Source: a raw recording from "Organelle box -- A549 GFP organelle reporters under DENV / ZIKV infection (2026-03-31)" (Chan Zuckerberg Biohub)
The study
Live human lung adenocarcinoma cells (A549), each well carrying one GFP-tagged organelle marker, were imaged in 3D every 6 h on a spinning-disk confocal, either uninfected (two wells), with Dengue virus or with Zika virus. For this marker there are 17 uninfected fields, 9 Dengue and 9 Zika.

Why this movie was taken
It is one uninfected control field, from well B6, for comparison with infected wells. Left: GFP-tagged RAB11A, a marker for recycling endosomes, as a maximum projection that may not span the cells' whole depth. Right: label-free phase, one plane, reconstructed from brightfield. The archive's predicted nucleus and membrane channels are not shown. Scale 0.352 µm per pixel. There are only 4 frames, at 0, 6, 12 and 18 h after the first; cells can move, divide or detach unseen between them. Filming began a few hours after virus was added to the infected wells. Fluorescence is shown with gamma 0.7 and fixed contrast, and the brightest parts can saturate; bleaching, drift and focus are uncorrected. Fields of one well may overlap and are not independent replicates.

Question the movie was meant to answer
Without virus, how do the RAB11A signal and the cells' number, shape and arrangement behave over 18 h?

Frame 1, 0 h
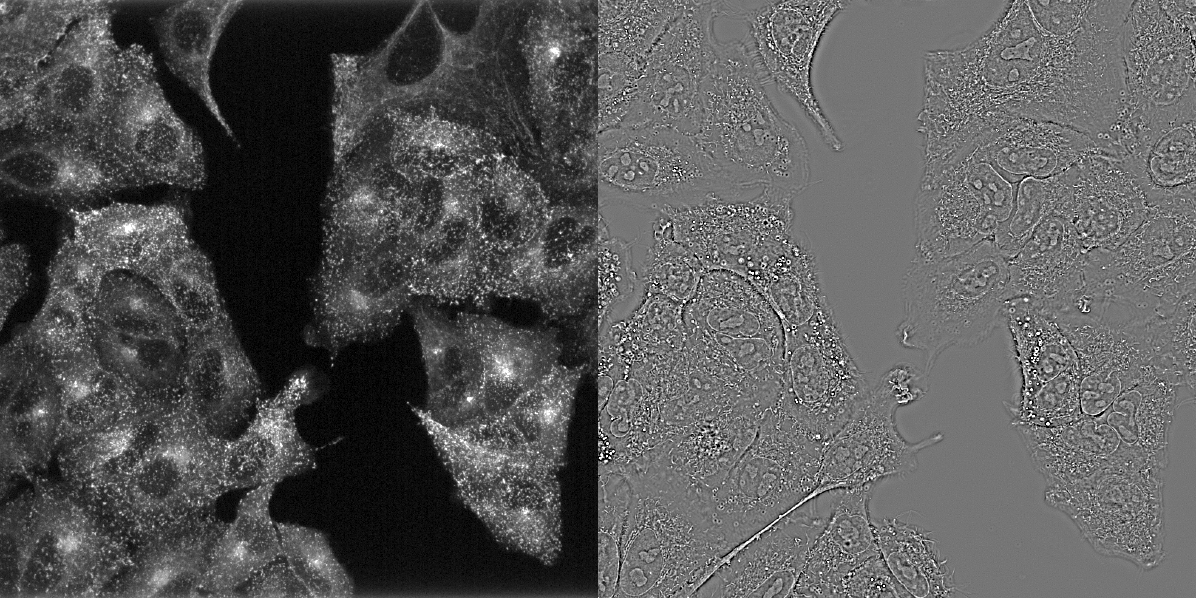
These A549 cells, a lung adenocarcinoma line of alveolar epithelial origin, are growing as flat islands that cover about three quarters of the field, with bare substrate between them. RAB11A is a small GTPase that, when GTP-bound, sits on recycling endosomes and recruits motor adaptors and tethers. From other work, it returns internalised receptors, integrins and adhesion proteins to the plasma membrane (PMC10323252), using a pericentrosomal hub and vesicles that move out along microtubules and actin.

Both pools appear here: most cells hold a hazy, bright cluster beside a dark nucleus, plus many puncta reaching the cell margins, so the recycling system looks intact and widely dispersed. Tagged RAB11A varies between neighbours. A large cell bordering the gap, for instance, has few puncta and a faint fibrous pattern, perhaps from differing expression or cell state.

The cells are mostly spread, with nucleoli visible in phase, and none is clearly in mitosis. In the left island, two closely apposed nuclei share a smooth oval outline, each with its own RAB11A cluster and with a thin RAB11A-bearing strip between them; they may belong to recent daughters, though the division was not seen. Tapered tails and thin processes at free edges suggest motility. One strongly labelled cell pushes a protrusion into the gap, full of RAB11A puncta and capped by a granular, faintly labelled lobe; this is probably a ruffling or blebbing tip, though adhering debris is possible.

The series will show how much recycling endosomes, cell number and packing change without virus, the baseline for judging Dengue or Zika effects.

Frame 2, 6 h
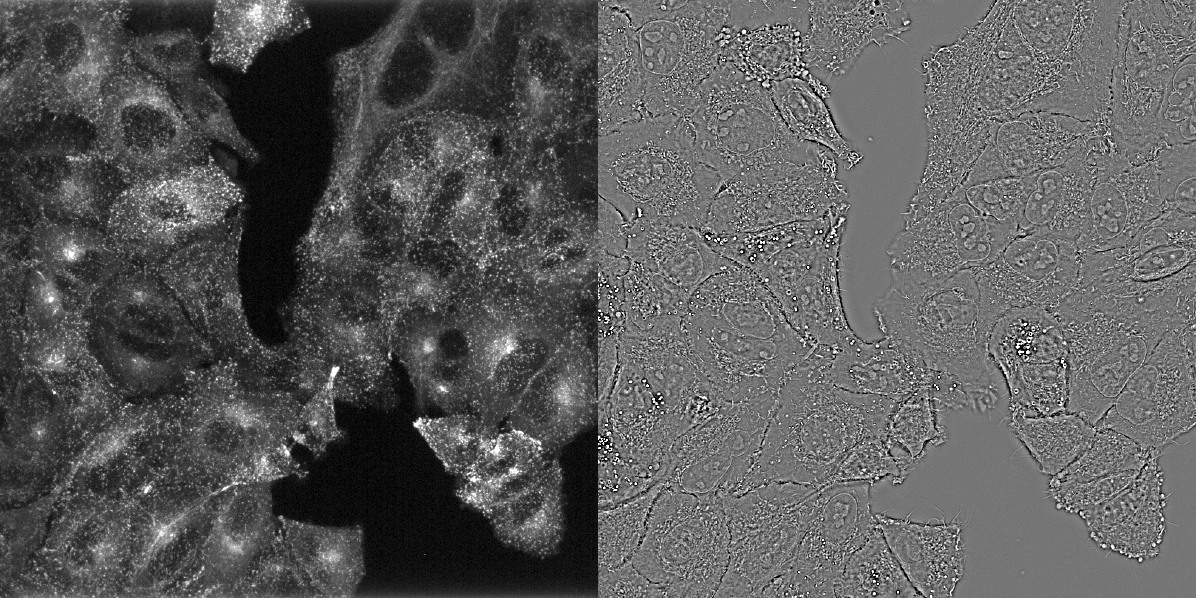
The A549 islands have spread and joined, probably by lamellipodial crawling and new cell–cell contacts: cover has risen from about 75% to 85%, and the upper channel has narrowed from roughly 30–48 to 11–36 µm. Cells from both sides now meet across the middle of the gap, and the clefts that divided the left and right islands have largely closed. Bare substrate remains above and below the bridge, so advance was uneven. Growth could contribute, but no mitotic figure is visible and 6 h sampling could miss divisions. A strongly labelled cell also now stands in the gap at the upper border of the field, where none was visible before, so entry from outside helps too.

RAB11A still labels dispersed puncta and perinuclear clusters. The signal over the cells is only about 7% lower, and puncta keep nearly the same density, about 10–11 per 100 µm². Slight thinning of spreading cells, bleaching or focus could each explain so small a drop. A bright, punctate cell now occupies the left shore of the channel. The bright group at the lower right keeps its brightness and its footprint, but its edges have thickened and become beaded, with fine fibres left on the substrate, as if its margin had stopped advancing or was pulling in.

The oval pair persists, with clusters flanking two nuclei on opposite sides. Phase shows no clear cell border between the nuclei, so one binucleate cell is also possible. The granular tip in the gap is no longer identifiable; a narrow, RAB11A-rich tip now stands near that place, but whether it is the same protrusion is unseen.

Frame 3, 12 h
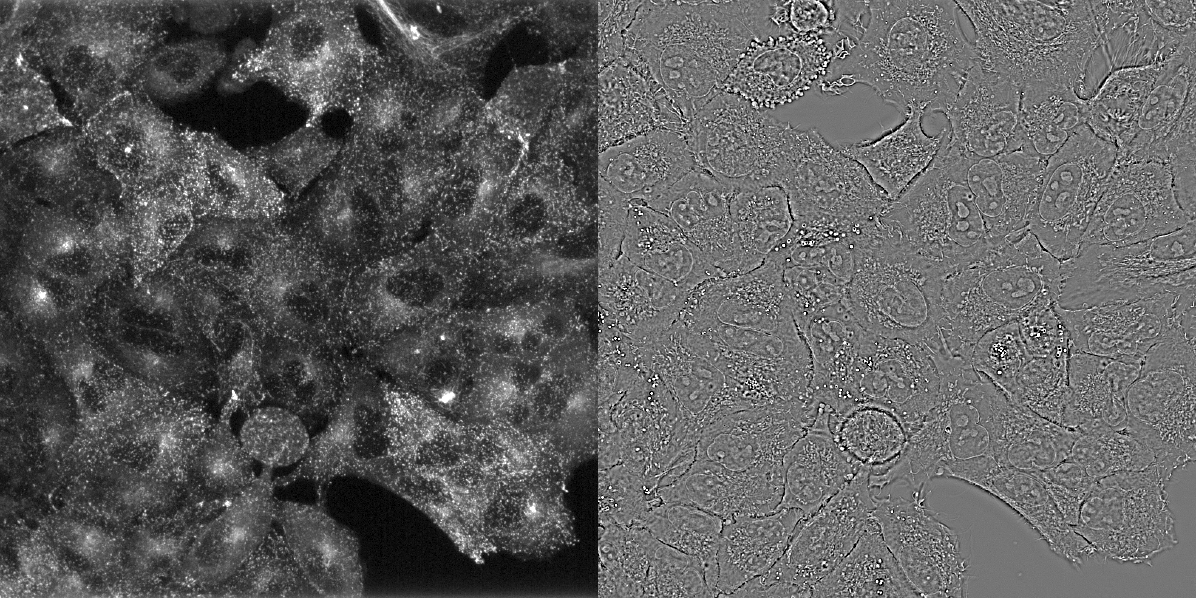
The A549 islands have knitted into a nearly continuous sheet covering about 93% of the field: the upper channel is reduced to a small pocket beside a bridging cell, and the lower gap has shrunk. A strongly labelled cell, probably the one seen at the upper border at 6 h, now fills much of the former channel. The bright lower-right group has spread by about a third, its free edge now a smooth concave arc, probably contractile actin between adhesions.

Near the lower gap, one cell has rounded into a sharply outlined body about 24 µm across, with RAB11A puncta throughout and no clear nucleus or single cluster. This is probably mitotic rounding, though early death is possible and no chromosomes are resolved. Where one strongly labelled cell lay at 6 h, two or three adjoining cells now share a similar bright, punctate pattern, consistent with unseen division or with migration.

A granular, ragged-edged cell at the upper margin resembles one there at 6 h. It still has an outlined nucleus but its RAB11A looks blurred, so it has probably pulled up off the substrate, and may be retracting or stressed; a small rounded cell, cut off by the border, lies against it. Elsewhere clusters and puncta persist, with puncta at the same density as before.

In the oval pair, the nuclei are pressed flat against each other with only a thin, faint RAB11A line between them. A brighter strip lay there at 0 h, so the line is not new, and it does not decide between two cells and one binucleate cell.

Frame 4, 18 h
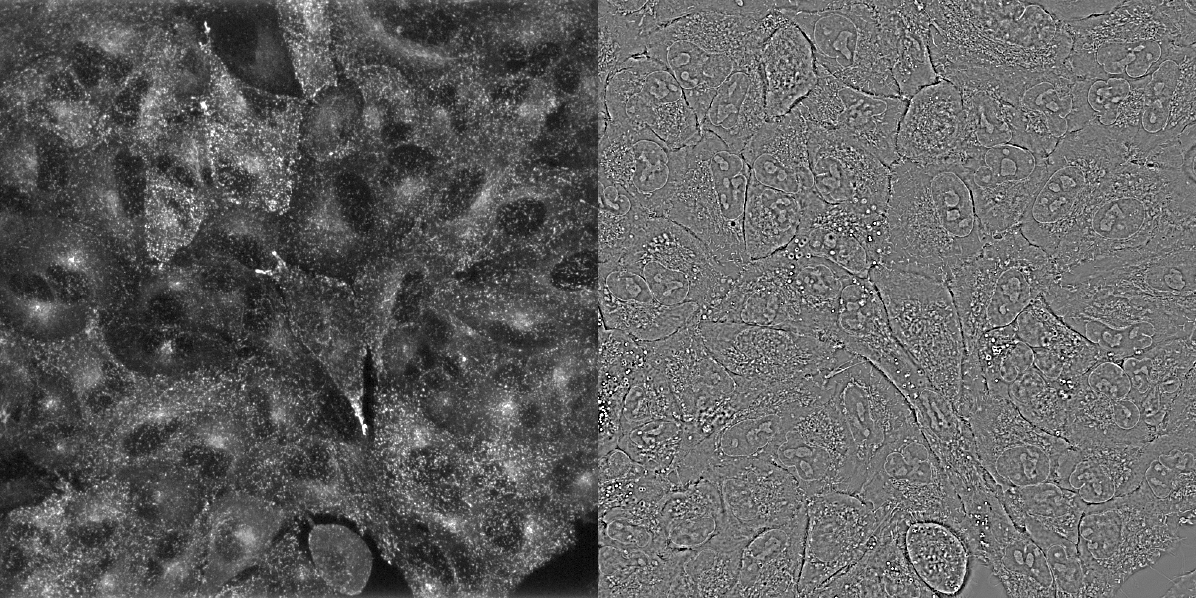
The A549 sheet is now almost closed, covering about 98–99% of the field: cells fill the upper pocket, and bare substrate remains mainly along the lower margin. A dim area near the top is not empty, since phase shows cells there with little RAB11A signal. Cells are also more numerous: roughly 65 nuclei are visible against about 40 at 0 h, so the extra ground is matched by extra cells, from division or entry, and the average cell is no larger. Closure has not frozen the sheet. A dimmer cell now lies between strongly labelled neighbours in the region where bright cells touched at 12 h, so cells probably still exchange neighbours. Those cells keep their bright puncta, favouring lasting expression differences.

In mid-sheet, a wedge-shaped cell tapers between its neighbours, with RAB11A concentrated at its pointed corners. This may be recycling endosomes delivered to protrusions, or membrane held in retracting tails.

The rounded cell is gone from its site. It may have divided and respread, moved or detached. A smooth oval cell at the lower gap, about 50 µm away, also shows no clear nucleus; it could be the same cell or another one rounding up.

Where the oval pair lay, a sharp border now runs between two cells, probably the same pair, which favours two cells over one binucleate cell. Their clusters are no longer both on the far sides: the lower one now lies over its nucleus.

Across 18 h without virus, packing and shape changed greatly, while perinuclear clusters and dispersed puncta persisted.

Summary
RAB11A on recycling endosomes helps return internalised receptors and adhesion proteins to the surface, a supply that moving cells are known from other work to use; in A549 cells, losing the RAB11 effector RCP slowed migration in most assays (PMC5739595). At 0 h, A549 islands faced each other across bare substrate, covering about 75% of the field, with RAB11A in hazy juxtanuclear clusters and in puncta reaching the margins. By 6 h, cells had met across mid-gap (85% cover). By 12 h (93%), the upper gap was a small pocket, and one cell beside the lower gap had rounded up with scattered puncta, probably in mitosis. By 18 h, the sheet was almost closed (98–99%), with bare substrate mainly along the lower edge, and cells were probably still exchanging neighbours. Crawling probably carried cells into the gap, while added cells, from division or from outside the field, supplied the extra cover; neither was followed directly. Both RAB11A pools persisted, so the recycling compartment kept its general layout while cells changed shape and contacts. Its transport activity was not measured.

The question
This movie answers much of it. Arrangement is clear: separate islands at 0 h, a bridge at 6 h, a nearly continuous sheet at 12 and 18 h. Cells at the margins changed from having free edges and tails to mostly polygonal, tightly packed shapes. RAB11A distribution is also clear: clusters and puncta in all four frames, with puncta steady at about 10–11 per 100 µm² of cell. Intensity is nearly steady too: the signal over cells fell about 7% by 6 h and then held, which thinning, bleaching or focus could explain, and total signal rose by about a third, in step with cover. Two other uninfected fields, one from each well, closed similarly and lost about 8–12% by 18 h. Nuclei counted by eye rose from roughly 40 to 65, a count uncertain by several at each time; cells can enter from outside, and no complete division was seen, so the division rate is unknown. Any viral effect needs the infected fields.

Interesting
1. RAB11A concentrates at narrow tips and corners, at 6 h beside the lower gap, at 12 h beside the rounded cell and at 18 h on the wedge-shaped cell. It could mark delivery of adhesion proteins or membrane gathered in retracting tails. The enrichment is fairly certain, the cause unknown. Minute-scale imaging with membrane and integrin markers would separate these.

2. Strongly labelled cells sit beside dim ones at 6, 12 and 18 h, with about a twofold difference. Inherited expression differences, cell state or cell thickness could explain this. The contrast is certain; clonal origin is a guess. Lineage tracking plus RAB11A antibody and a volume marker would test it.

3. Paired nuclei share an oval outline with RAB11A clusters on opposite sides at 0, 6 and 12 h. At 18 h, a sharp border divides two cells at the same place, and one cluster lies over its nucleus. If they are the same pair, as is likely, they are two cells, perhaps daughters with opposed centrosomes, and not one binucleate cell. The early pattern is fairly sure, the origin open. Staining for centrosomes and E-cadherin, with frequent imaging, would decide.

